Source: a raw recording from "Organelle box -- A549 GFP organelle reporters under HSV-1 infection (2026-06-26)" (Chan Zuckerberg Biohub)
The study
Live A549 human lung adenocarcinoma cells, each well carrying one GFP-tagged organelle marker, are left uninfected or given mCherry-tagged herpes simplex virus 1 (HSV-1) at MOI 3 and imaged on a spinning-disk confocal.

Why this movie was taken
It is one of 32 infected fields (wells B6, C6) with this marker, alongside 9 uninfected fields (A6), in a systematic collection; it was not chosen for what it shows. Top left: GFP-tagged CLTA, marking clathrin-coated vesicles, maximum projection that may not span the full cell depth. Top right: label-free phase reconstructed from brightfield, one plane. Bottom left: the virus's mCherry, which fills infected cells, one plane. Bottom right: Hoechst (DNA), one plane. Seven frames at 0, 3, 6, 9, 12, 15 and 18 h after virus addition; 0.352 µm per pixel. Fluorescence is reduced in size, with gamma 0.7 and fixed contrast; the brightest parts can saturate. Bleaching, drift and focus are uncorrected. Cells can move, divide or detach unseen between frames. Fields of one well may overlap.

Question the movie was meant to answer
Do the CLTA signal, cell shape, DNA staining and viral mCherry change over 18 h after virus addition, and if so, when and in which cells?

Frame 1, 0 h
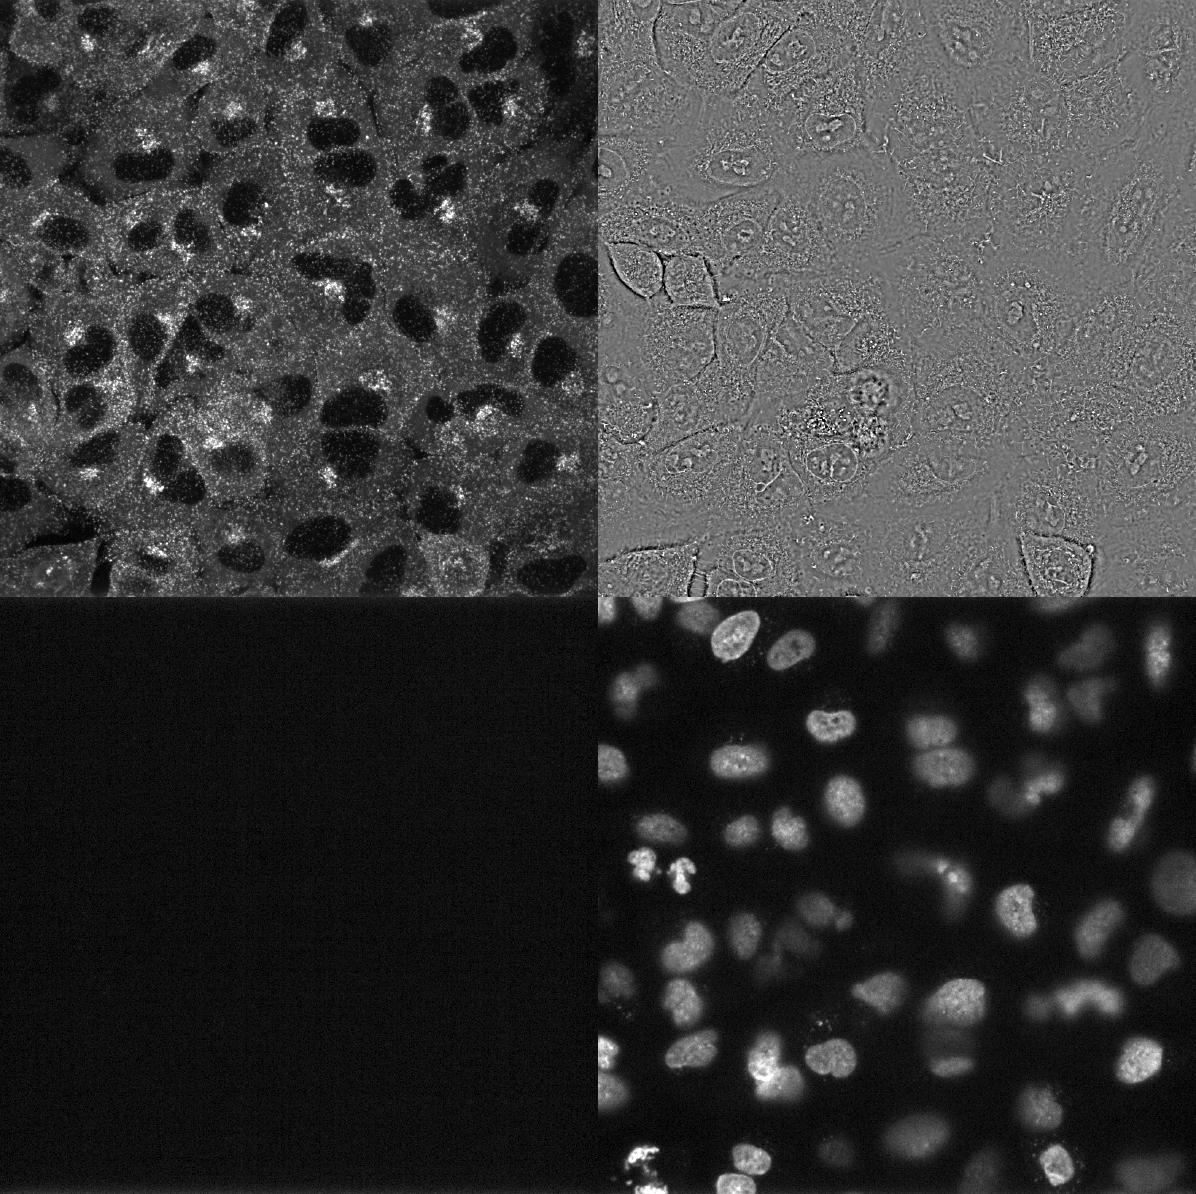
These A549 lung epithelial cells form a nearly confluent, flat sheet, and their clathrin trafficking is at its starting state. CLTA, a clathrin light chain, decorates the coats that bud vesicles from the plasma membrane, endosomes and trans-Golgi network. Each role shows here: fine puncta scattered across the cytoplasm are probably coated pits, vesicles and endosomes, while the dense cluster beside most nuclei is probably Golgi and recycling-endosome clathrin. A diffuse haze suggests a soluble pool, and nuclei largely exclude the protein.

HSV-1 is known to deliver its genome to the nucleus, express genes in successive waves, and build replication compartments that displace host chromatin. New capsids later acquire envelopes from trans-Golgi and endosomal membranes, so the virus could disturb the juxtanuclear clathrin. The viral mCherry must be newly made, so it reports viral gene expression rather than entry.

No cell shows mCherry above background, as expected before expression; virus may already be attached. Most nuclei have textured chromatin, and phase shows nucleoli in many, though several nuclei are lobed. A few cells already differ: two small, sharply outlined neighbours hold compact, irregular DNA, perhaps after a recent division or in early death, and a granular, rounded cluster may be dying cells. These predate any viral effect.

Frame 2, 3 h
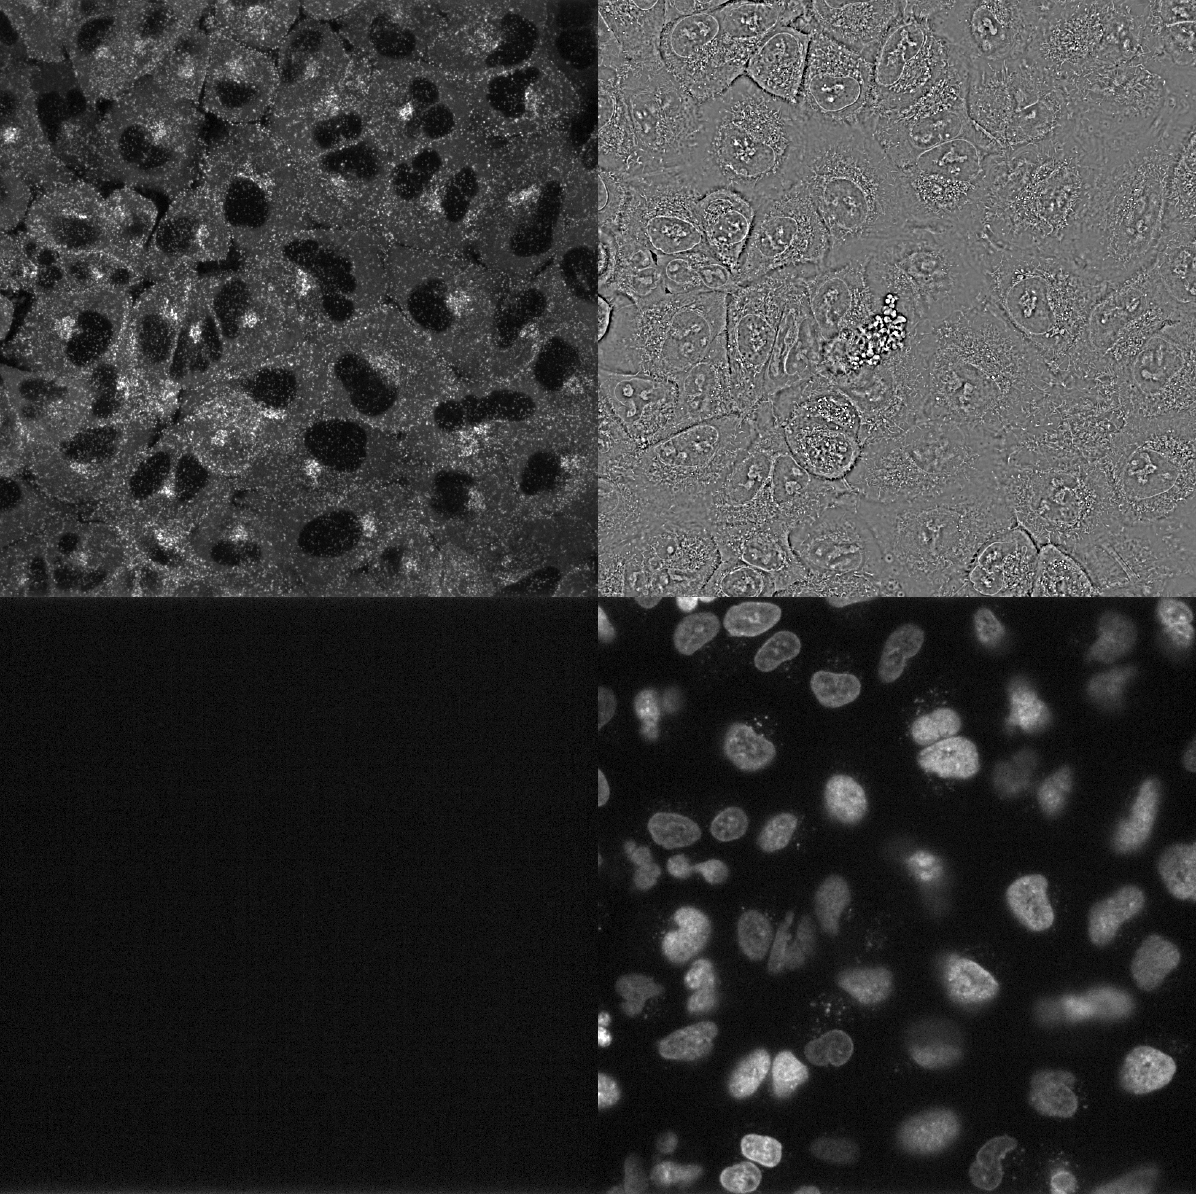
Infection, if it has begun, is still silent at the reporter level: no cell shows viral mCherry above background at 3 h. Virus has probably entered some cells and started immediate-early expression by now, but entry is invisible here, and the fluorescent protein must still accumulate and mature. The clathrin system shows no clear reorganisation, with peripheral CLTA puncta and juxtanuclear clusters persisting, and host chromatin stays textured without obvious clearing. Sharper nuclear rims and more visible perinuclear Hoechst specks in some cells may partly reflect focus.

The clearest change is probably the cell cycle. The two small neighbours with compact, irregular DNA now appear as flatter cells whose decondensed nuclei are lobed or split into several bodies. This favours recent division over early death, perhaps with faulty chromosome segregation. The granular refractile cluster has shifted and broken into vesicle-like bodies, consistent with dying-cell remnants that predate viral expression.

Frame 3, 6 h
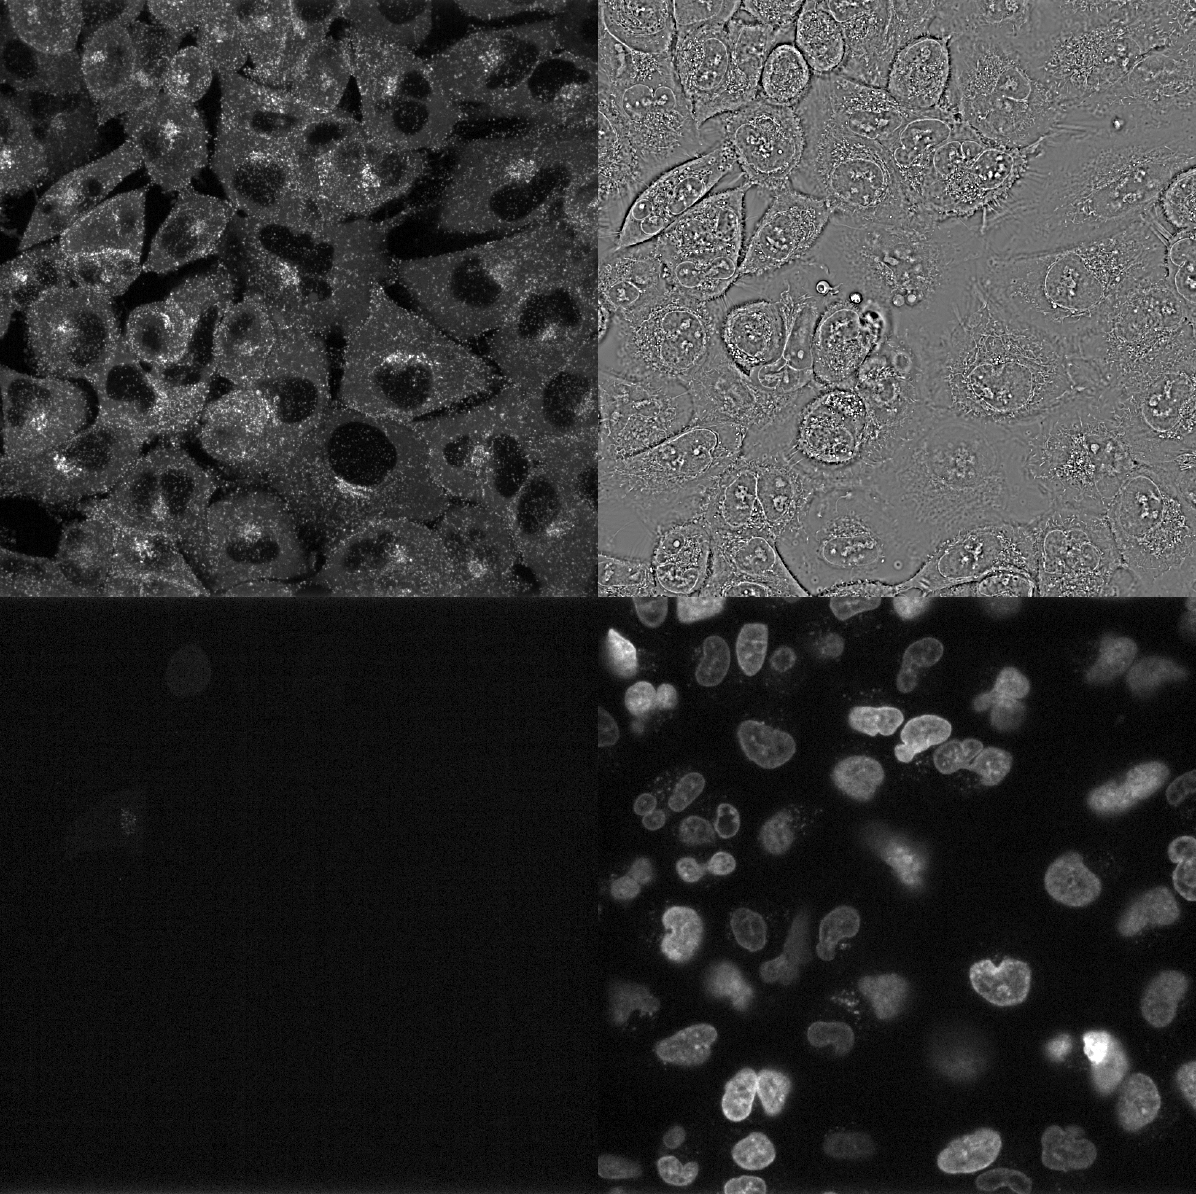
Viral gene expression now reaches detection in a small minority: two separate cells, about 65 µm apart, carry faint mCherry and a third is at trace level, so their genomes must have reached the nucleus and been expressed. One is compact and rounded, with a small nucleus whose Hoechst forms a rim. In the other, an angular cell, mCherry granules lie inside a small nucleus with a hollow DNA pattern. Such clearing fits early replication compartments pushing chromatin aside, though two nuclei cannot establish it. Most cells remain dark, probably because entry and expression are asynchronous.

The sheet is also loosening. Many cells have contracted into rounded or angular shapes, opening gaps and leaving thin retraction fibres; cell-free area rises from about 10% to 14%. Most of the retracting cells are mCherry-negative, but uninfected fields imaged the same way stay spread, so infection below detection or signals from infected neighbours are likelier than imaging stress.

CLTA puncta and juxtanuclear clusters persist, including in retracted cells, so clathrin trafficking shows no general collapse, although the most intense clusters are fewer than at 0 h. One very bright, compact DNA body beside a nucleus suggests condensed chromatin, perhaps from a dying cell.

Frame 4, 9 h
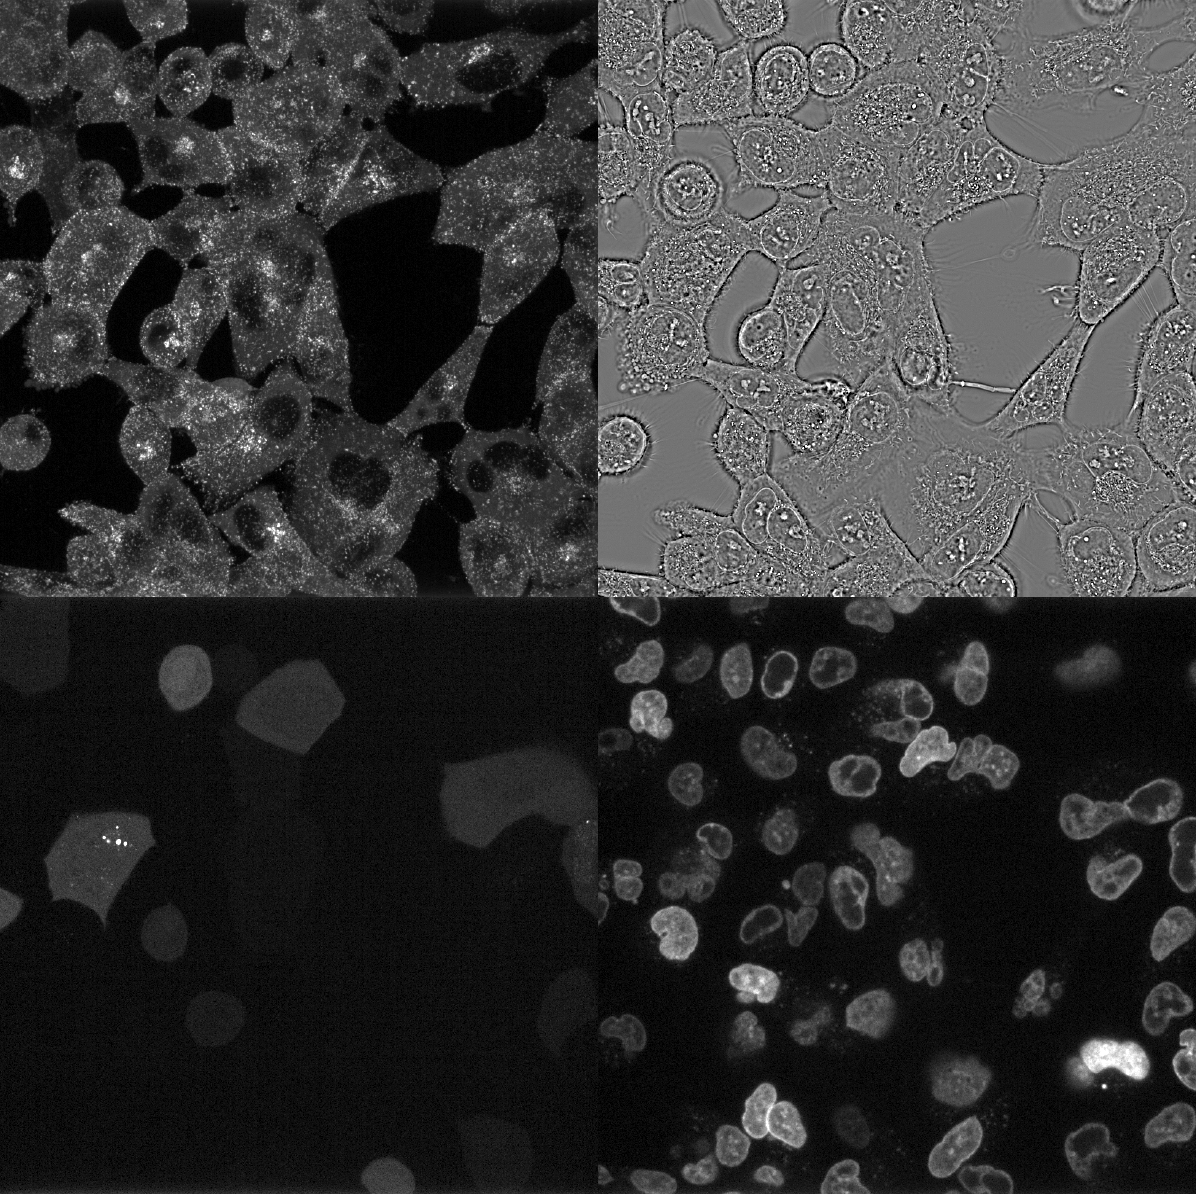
HSV-1 gene expression has now spread to about fifteen cells, with very uneven mCherry levels that probably reflect staggered entry and expression; the large multinucleate central cell is among those just above background. Many positive cells have nuclei where Hoechst is confined to a thin rim or a few strands around dark cavities. This now strongly supports replication compartments enlarging and marginalising host chromatin, which is known to move outward as the compartments expand [PMC6832731]. A few cleared nuclei sit in cells with little or no mCherry, so the reporter may lag behind nuclear remodelling. In the angular cell positive since 6 h, the fine nuclear mCherry granules have become several large bright foci inside the hollow nucleus, so a nuclear assembly or aggregate is likely.

The sheet has pulled apart: cells contract and some round up, leaving wide gaps, about 30% of the field, and thin tethers. Some retracting cells remain mCherry-dark, but uninfected sheets fill in rather than open over the same hours, which points to infection of the culture as the cause.

CLTA puncta persist in positive cells, while compact juxtanuclear clusters are becoming fewer and weaker, though not in every positive cell. The intensely stained DNA now fills a lobed nucleus in a spread cell, weakening my earlier suggestion of death.

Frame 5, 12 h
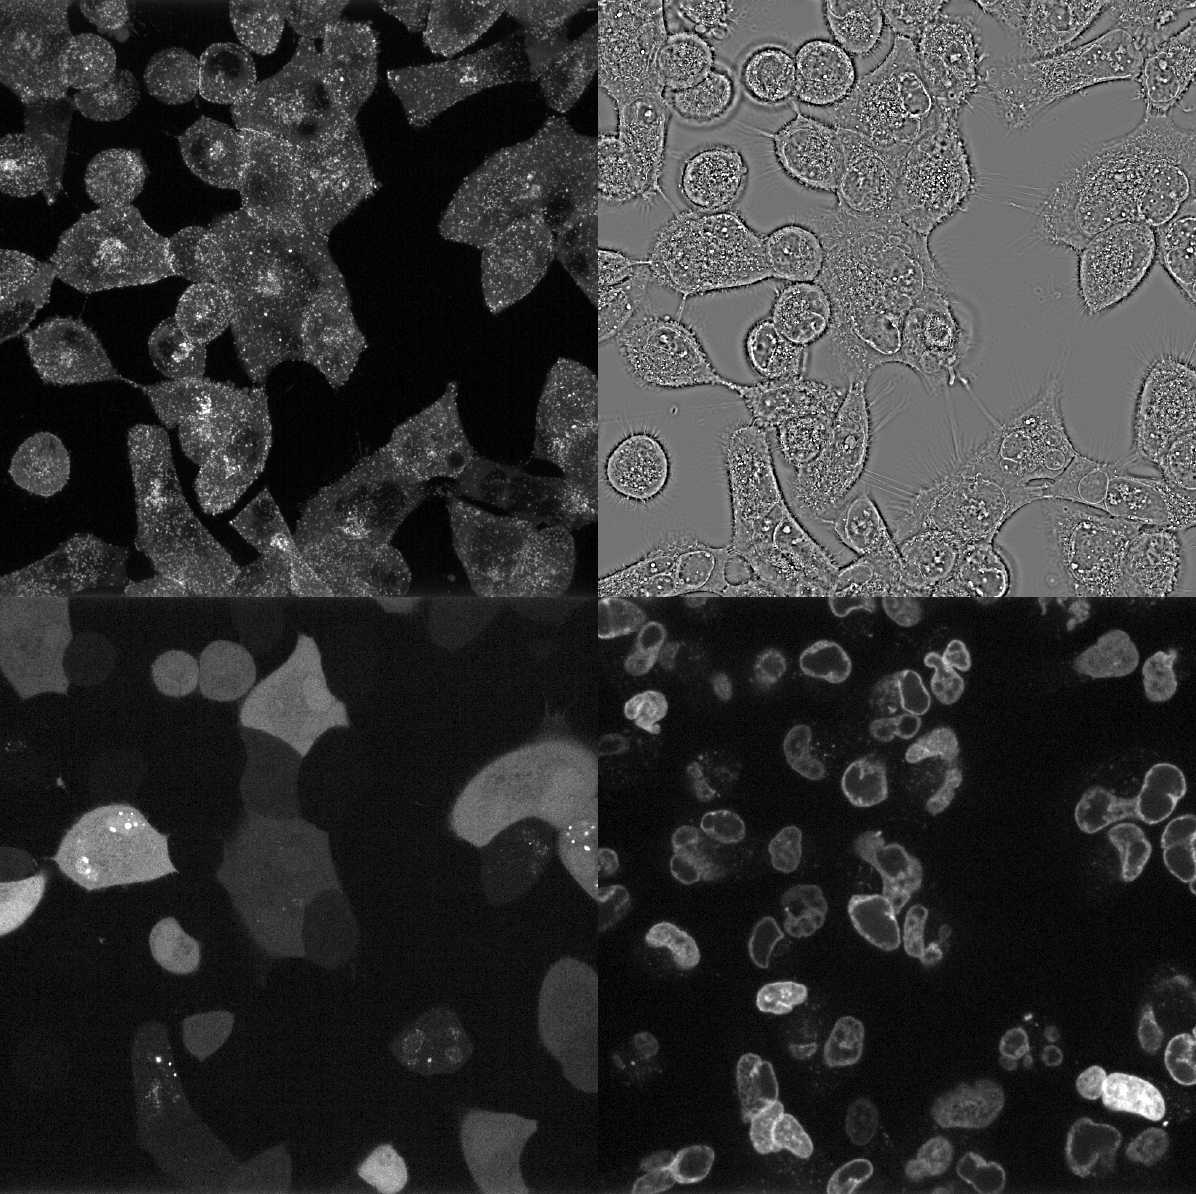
HSV-1 expression is accelerating: about twenty-five cells now carry mCherry, some barely, and most that were positive at 9 h have brightened. The large multinucleate central cell, only just detectable at 9 h, has brightened about tenfold above background, and its hollow nucleus is now prominent; other cells are newly and dimly positive, consistent with staggered infection. Rim-like Hoechst around dark interiors is more common, as expected if replication compartments continue to push host chromatin outward. The intensely stained nucleus stays filled and its cell lacks clear mCherry, so hollowing is not universal.

mCherry foci now appear in several cells, some with little diffuse signal. In one cell with several small nuclei the foci lie within the DNA outline of each nucleus, as in the angular cell, so nuclear aggregates or assembly sites fit better than lysosomes there. In another cell some foci lie outside the nucleus, so they need not share one origin.

Retraction has widened the gaps to about 40% of the field, leaving fans of thin fibres and more rounded cells, some mCherry-positive. Virus-driven loss of adhesion is increasingly plausible, though dim or dark cells retract too.

CLTA puncta remain abundant, but compact juxtanuclear clusters are again fewer. Some rounded or strongly positive cells show dispersed puncta without one, but the bright angular cell retains one, so clathrin redistribution does not simply track mCherry; rounding also confounds the projection.

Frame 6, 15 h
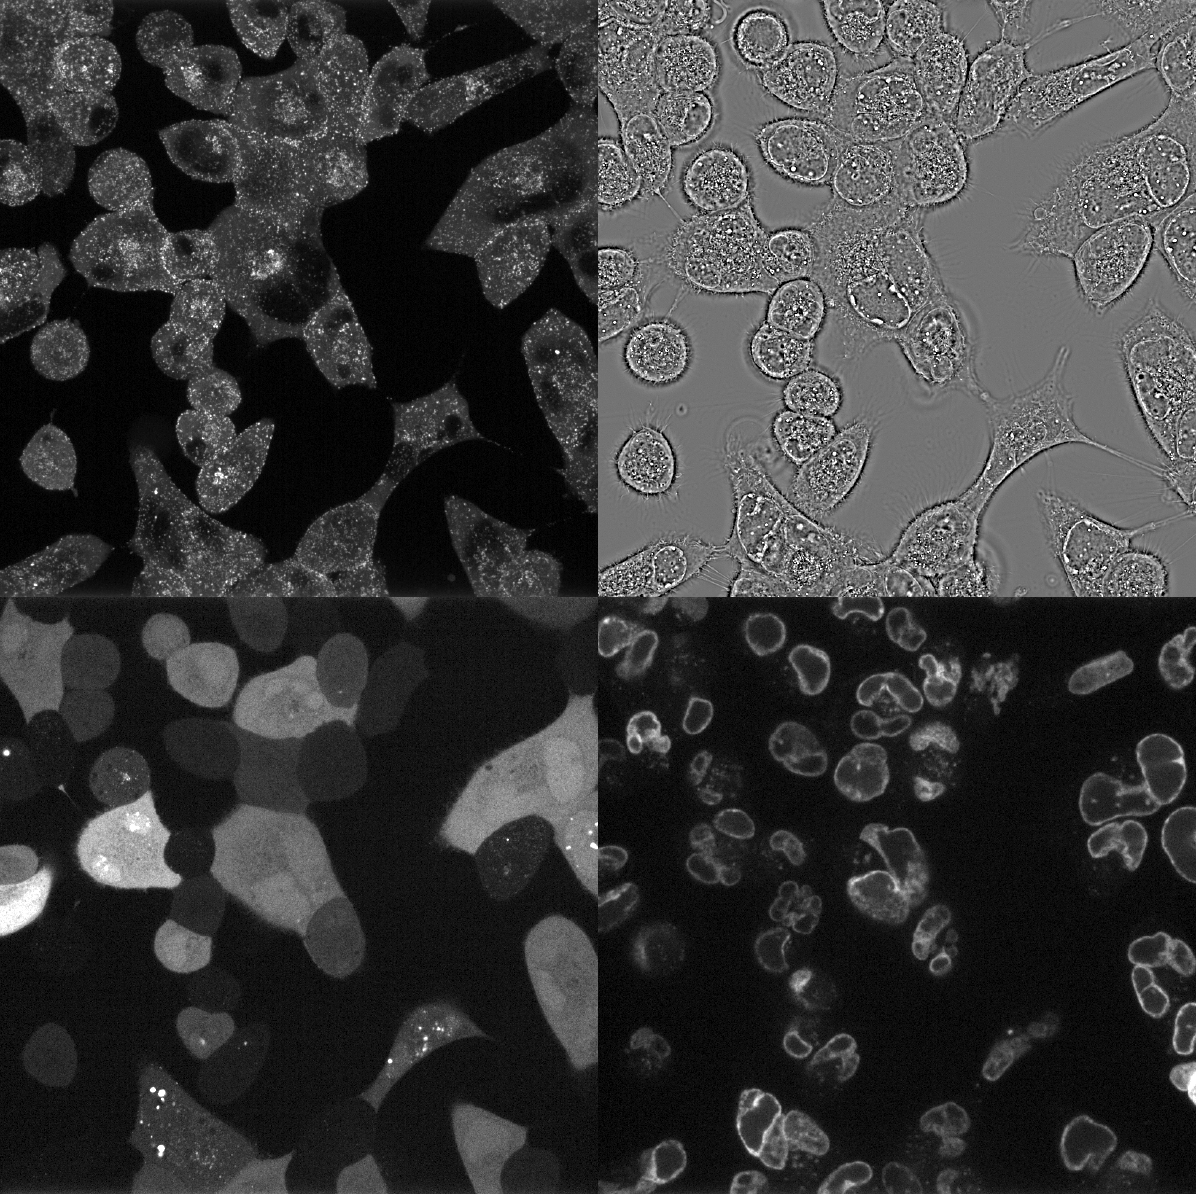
HSV-1 expression has become widespread: most cells now carry at least faint mCherry, and earlier positives have mostly brightened. The multinucleate central cell shows one of the larger rises, and several neighbours that were dark at 12 h are now dimly positive. Late starters or secondary spread could explain these; the movie cannot separate them. Some nuclei hold more mCherry than their cytoplasm, probably because the soluble protein enters them freely.

Host chromatin remains pushed into rims in many nuclei, consistent with persistent replication compartments. One dim-positive cell's DNA looks ragged and clumped, possibly chromatin collapse.

Clathrin redistribution, building since 9 h, is now clear. Several cells in the lower part of the field lose the compact juxtanuclear CLTA clusters seen at 12 h and show coarser, scattered puncta, suggesting Golgi or endosomal dispersal; HSV-1 is known to fragment and scatter the Golgi in other cells [PMC5572415]. The multinucleate cell keeps its cluster despite rising mCherry, so timing differs between cells.

Retraction continues, drawing one focus-bearing cell into a spindle with long tethers. One cell that was spread and dark at 12 h has rounded up in isolation with at most trace mCherry, so rounding can come before clear expression.

